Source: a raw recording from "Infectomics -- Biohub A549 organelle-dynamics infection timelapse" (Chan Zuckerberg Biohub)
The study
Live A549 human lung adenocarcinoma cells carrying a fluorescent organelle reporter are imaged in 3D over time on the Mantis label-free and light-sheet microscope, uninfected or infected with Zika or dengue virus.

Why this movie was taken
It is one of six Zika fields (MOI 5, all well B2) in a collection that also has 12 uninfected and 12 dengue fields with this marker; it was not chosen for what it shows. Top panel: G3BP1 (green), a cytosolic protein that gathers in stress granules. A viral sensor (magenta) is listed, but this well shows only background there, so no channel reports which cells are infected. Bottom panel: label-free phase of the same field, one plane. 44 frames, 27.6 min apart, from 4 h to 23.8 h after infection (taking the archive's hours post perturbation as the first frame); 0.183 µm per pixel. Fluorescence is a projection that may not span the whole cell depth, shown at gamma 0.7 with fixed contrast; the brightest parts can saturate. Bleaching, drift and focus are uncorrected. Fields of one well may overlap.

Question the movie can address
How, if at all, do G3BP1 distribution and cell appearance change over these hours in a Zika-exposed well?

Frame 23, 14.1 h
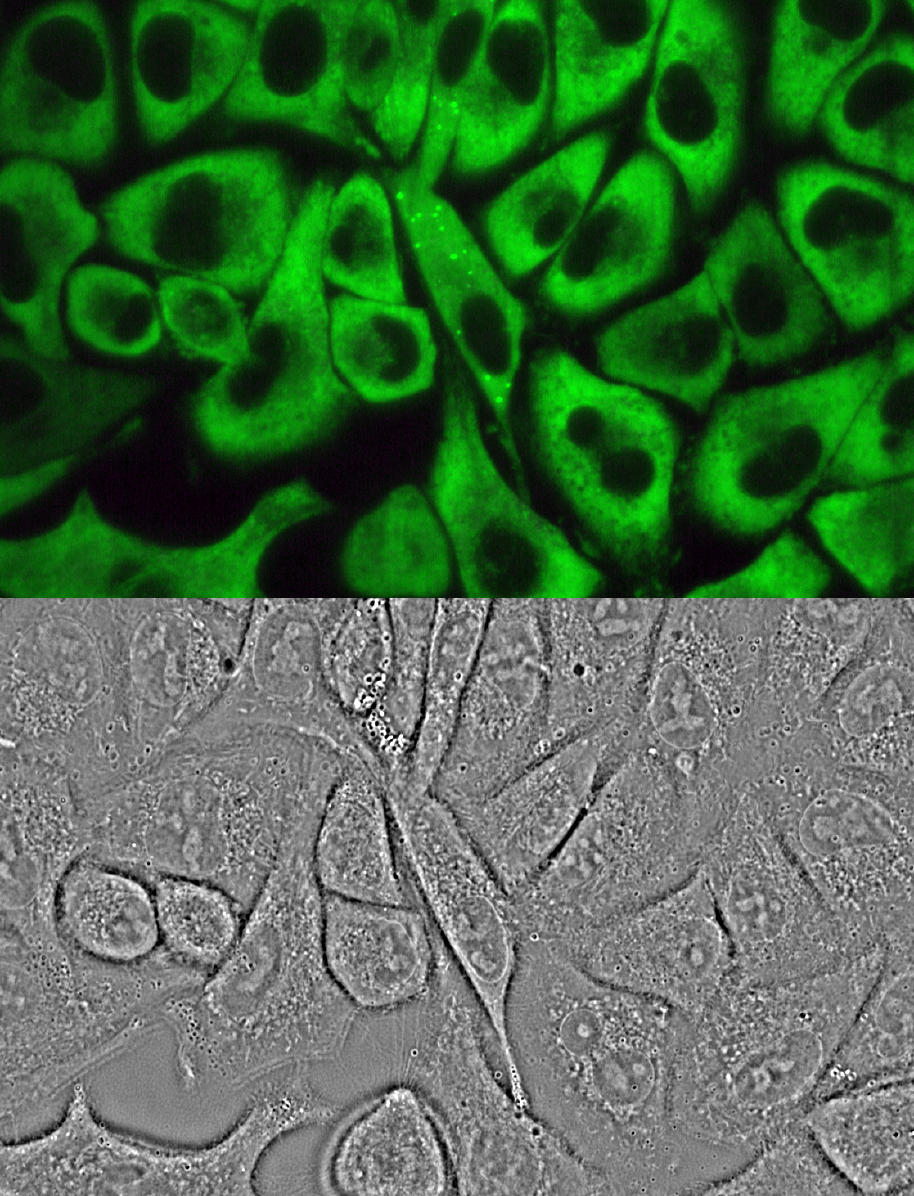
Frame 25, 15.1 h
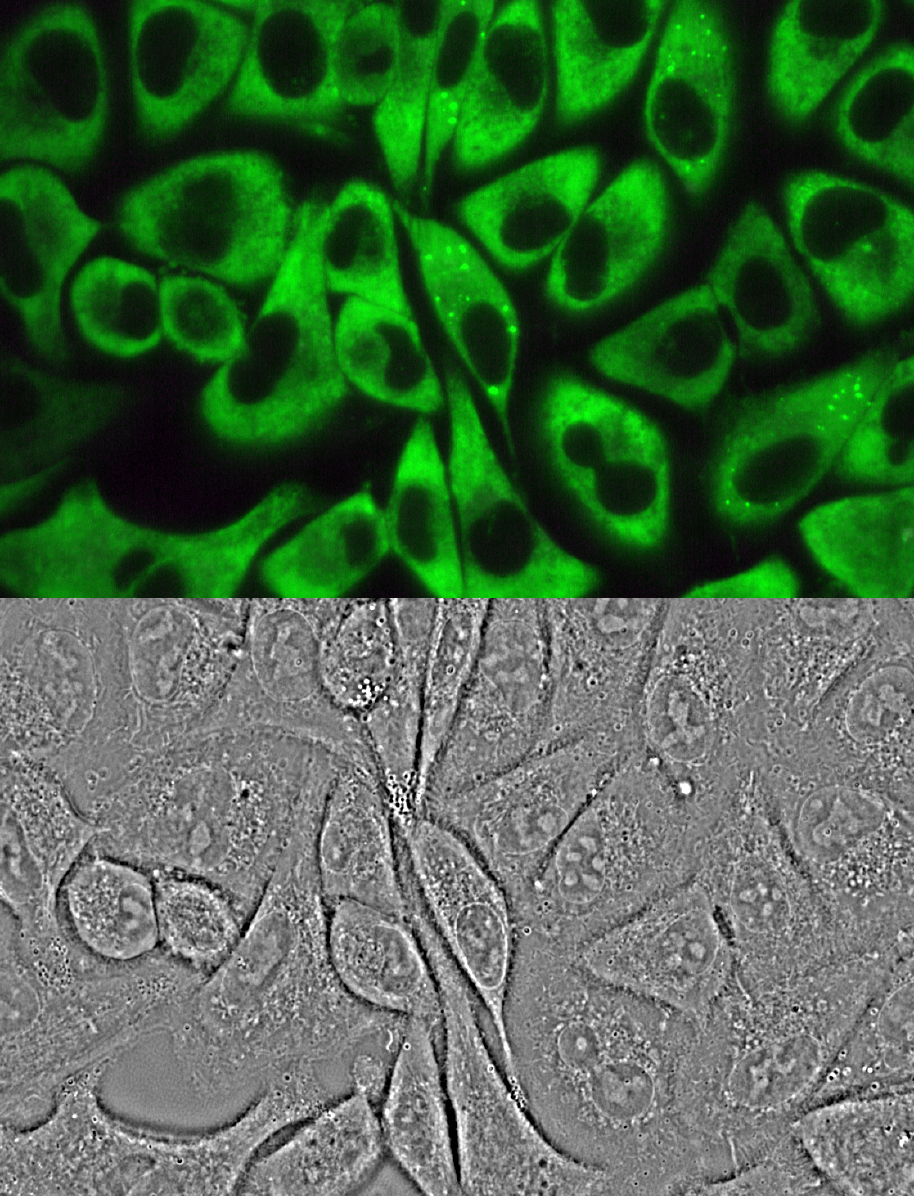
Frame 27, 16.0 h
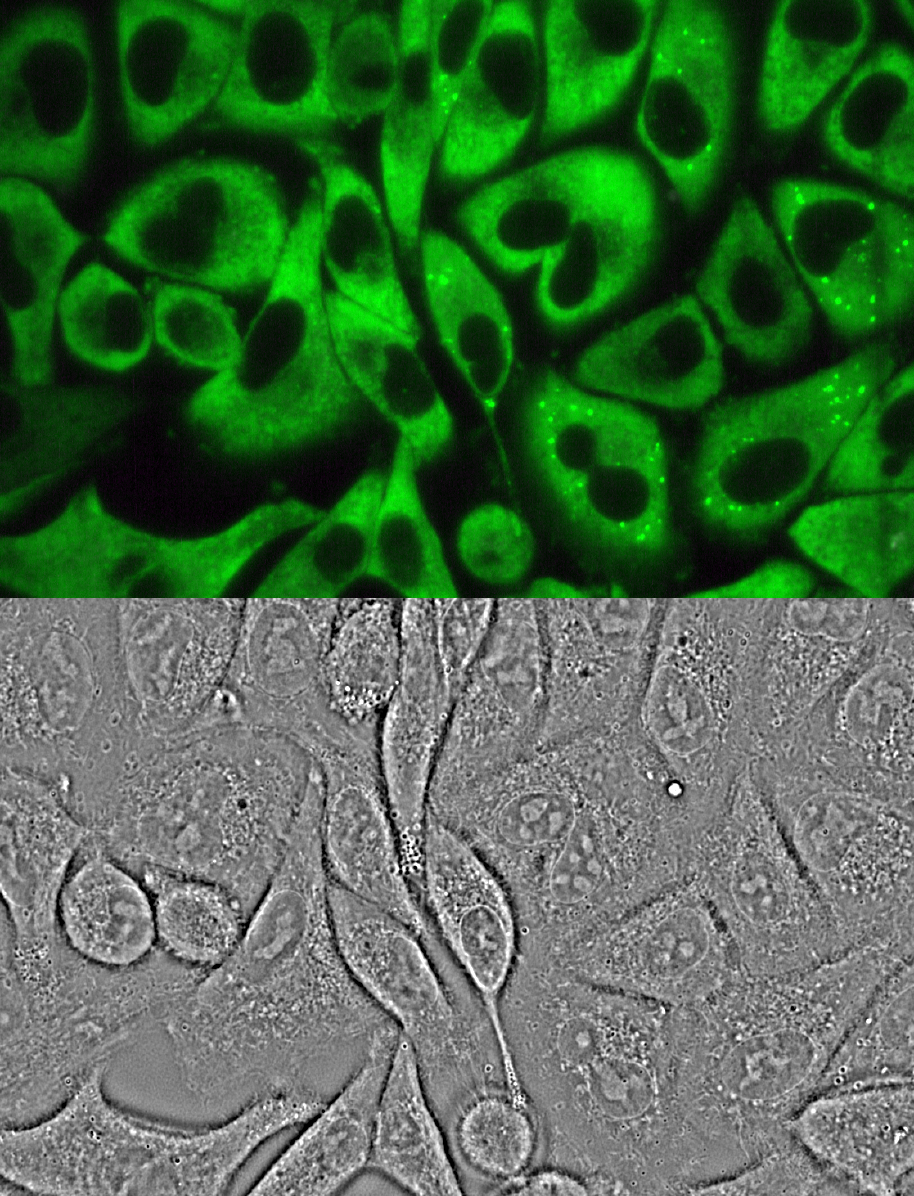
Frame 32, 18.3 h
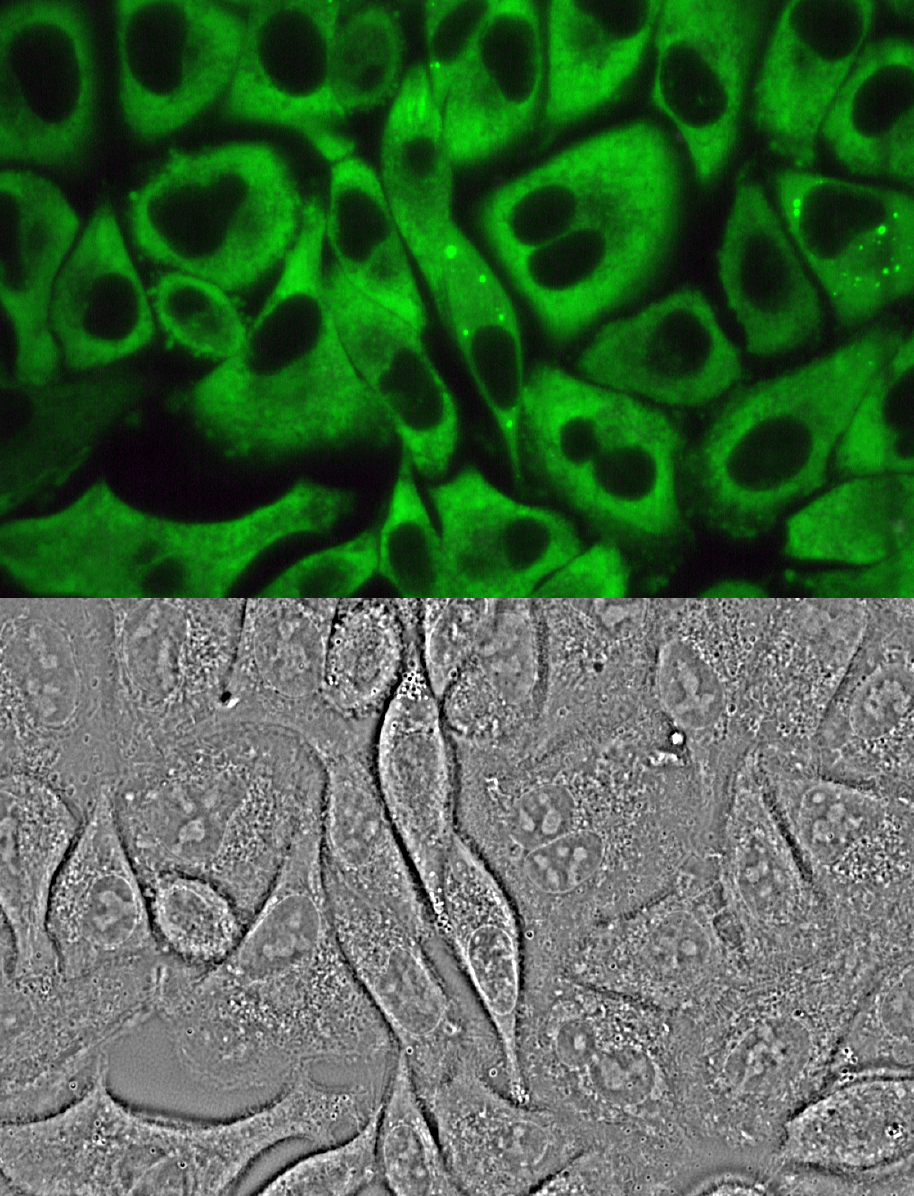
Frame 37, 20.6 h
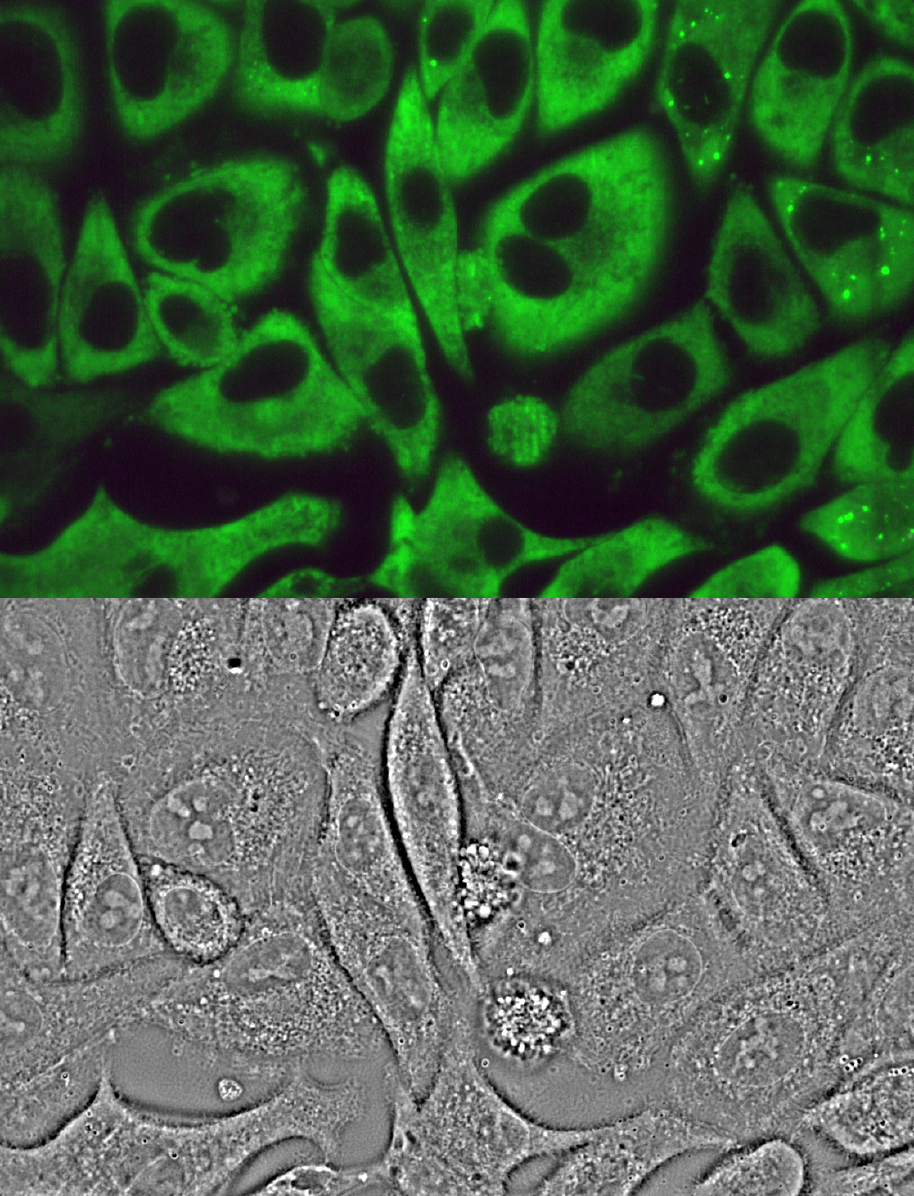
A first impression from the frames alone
Granules mark most cells that later die, even when the granules dissolve first. Seen: five of six early responders round up and bleb about 3-8 h after granule onset. The binucleate and broad cells had been smooth for some time before they collapsed, while the upper-right cell re-formed granules first. The sixth survives with a few granules. Smooth, well-followed cells such as the merged cell and the narrow cell stay alive. Inference: a granule episode may report damage already under way, with dissolution not meaning recovery. Infection is unmarked and six cells is few.

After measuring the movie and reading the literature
Most dying cells had earlier G3BP1 granules
In one Zika-exposed well, about 9 of 10 followed cell deaths came after bright G3BP1 granules, but only about 9 of 20 cells with early granules died before filming ended, so granules often came before death without reliably predicting it.

Not tested, stated first: nothing here measures infection, caspase, PKR or RNase L, and no full survival analysis was made. Cause and commitment to death are untested.

In the main field 5 of 6 early granular cells collapse into blebbed bodies 3.2-8.3 h after granule onset, and about fifteen smooth cells do not collapse. At least three cells that turned granular later are alive at the end. Only one of the five dead cells, the broad one, is smooth for hours (about five) before collapse. The binucleate cell is smooth for one or two frames, the upper-right re-forms granules, and the right-edge cell keeps them.

The other Zika fields weaken the prediction. In 001000 two cells carry granules from frame 24 to 44, about 9 h, and live; one later cell shows granules at frames 40-42, looks smooth at 44 and is alive. In 002001 two of four die, at frames 42 and 44. In 002000 none of three dies. In 001001 two of five die. That is 4 of 14, and 9 of 20 with the main field. 'Early' was set by eye in each field, after the fact; including later responders gives about 9 of at least 30. Much of this survival is censored by the end of filming.

Read backwards the link is stronger: about 9 of 10 followed, in-focus deaths after the wave had granules first. The exception is a cell at the top edge of 001001, partly outside the frame, collapsing at frame 41 with no granules in its visible part. Not classed: a grainy region at the top right of 002000, a small rough body at the upper right of 001000, and debris already present before the granule wave. Smooth cells that become vacuolated in the main field may also be failing without granules.

Could display or projection produce this? Granule appearance and collapse are seen over consecutive frames, collapse also in phase, and bright-end saturation is under 0.2% by then. A projection that misses part of the cell could hide granules, so 'dissolved' and 'never granular' are less secure than 'granular'. Brightness and focus vary, strongly in 001000 near frame 30. Frames 27.6 min apart can miss short episodes. Boxed counts in smooth cells overlap weakly granular ones, so those calls depend on the eye.

One uninfected field, nine frames, shows no granule wave; it is a different well.

The nearest opened paper, PMC7008361, films such granules in dsRNA-treated A549; PMC6613768 finds granules in a minority of fixed Zika-infected cells. What is left as new is only the per-cell order of granules and collapse, in one well. The fair claim: in these five fields, granules usually came before death, but did not ensure it.

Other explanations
1. Granule number, size or persistence, rather than presence, relates to outcome (about 10%). For: two cells in 001000 hold many granules and live. Against: right-edge cell held granules and died. Untested.
2. Field-level chance and choice of cells (about 15%): 5 of 6 was picked after the fact and is not met elsewhere (4 of 14). Against: very few smooth cells were seen to die.
3. Light or culture stress in this well, not Zika (about 10%): one sampled uninfected field shows no wave, but it is another well and only nine frames.
4. Granules missed or apparently dissolved because of focus or limited projection depth (about 5%): see full report.

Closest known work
Nearest opened: PMC7008361 (passages read). Live A549 and U-2 OS after poly(I:C): RNase L bodies form in 87% of wild-type A549, at 261 min on average, and RNase L breaks down preformed stress granules. Same: live G3BP1-type granules in this cell line, and granule disassembly. Differs: no Zika; the passages returned hold no per-cell fate.
PMC6613768 (passages read): fixed Huh7, Zika MOI 5, 24 h; about 10% of infected cells have TIA-1 granules, 1-25% by marker. Same: granules in a minority. Differs: fixed, no granule-to-death history in the passages read.
PMC4581211, PMC13426940, PMC12978184: abstract openings only, not opened; RNase L and apoptosis, sensor-specific granules, and chemical granules in live A549.
Left as new: only per-cell order of granules and collapse in Zika-exposed A549, in one well.

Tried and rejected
Whole-frame spot detectors (a check returned nothing) gave hundreds of peaks before granules and in the control: edges and texture. Phase-texture death detector fired on healthy cells, and its output was cut off within the main movie. Boxed counts work for strongly granular cells only and were run in the main movie only; other fields are eye readings of sampled frames. Rounded cells taken as division and not scored as death: 002000 frame 36, 001001 frame 44, uninfected frame 32. Debris present before the granule wave (for example 001001 frames 20-28) shows that cells also die without an observed granule stage; those were not followed.

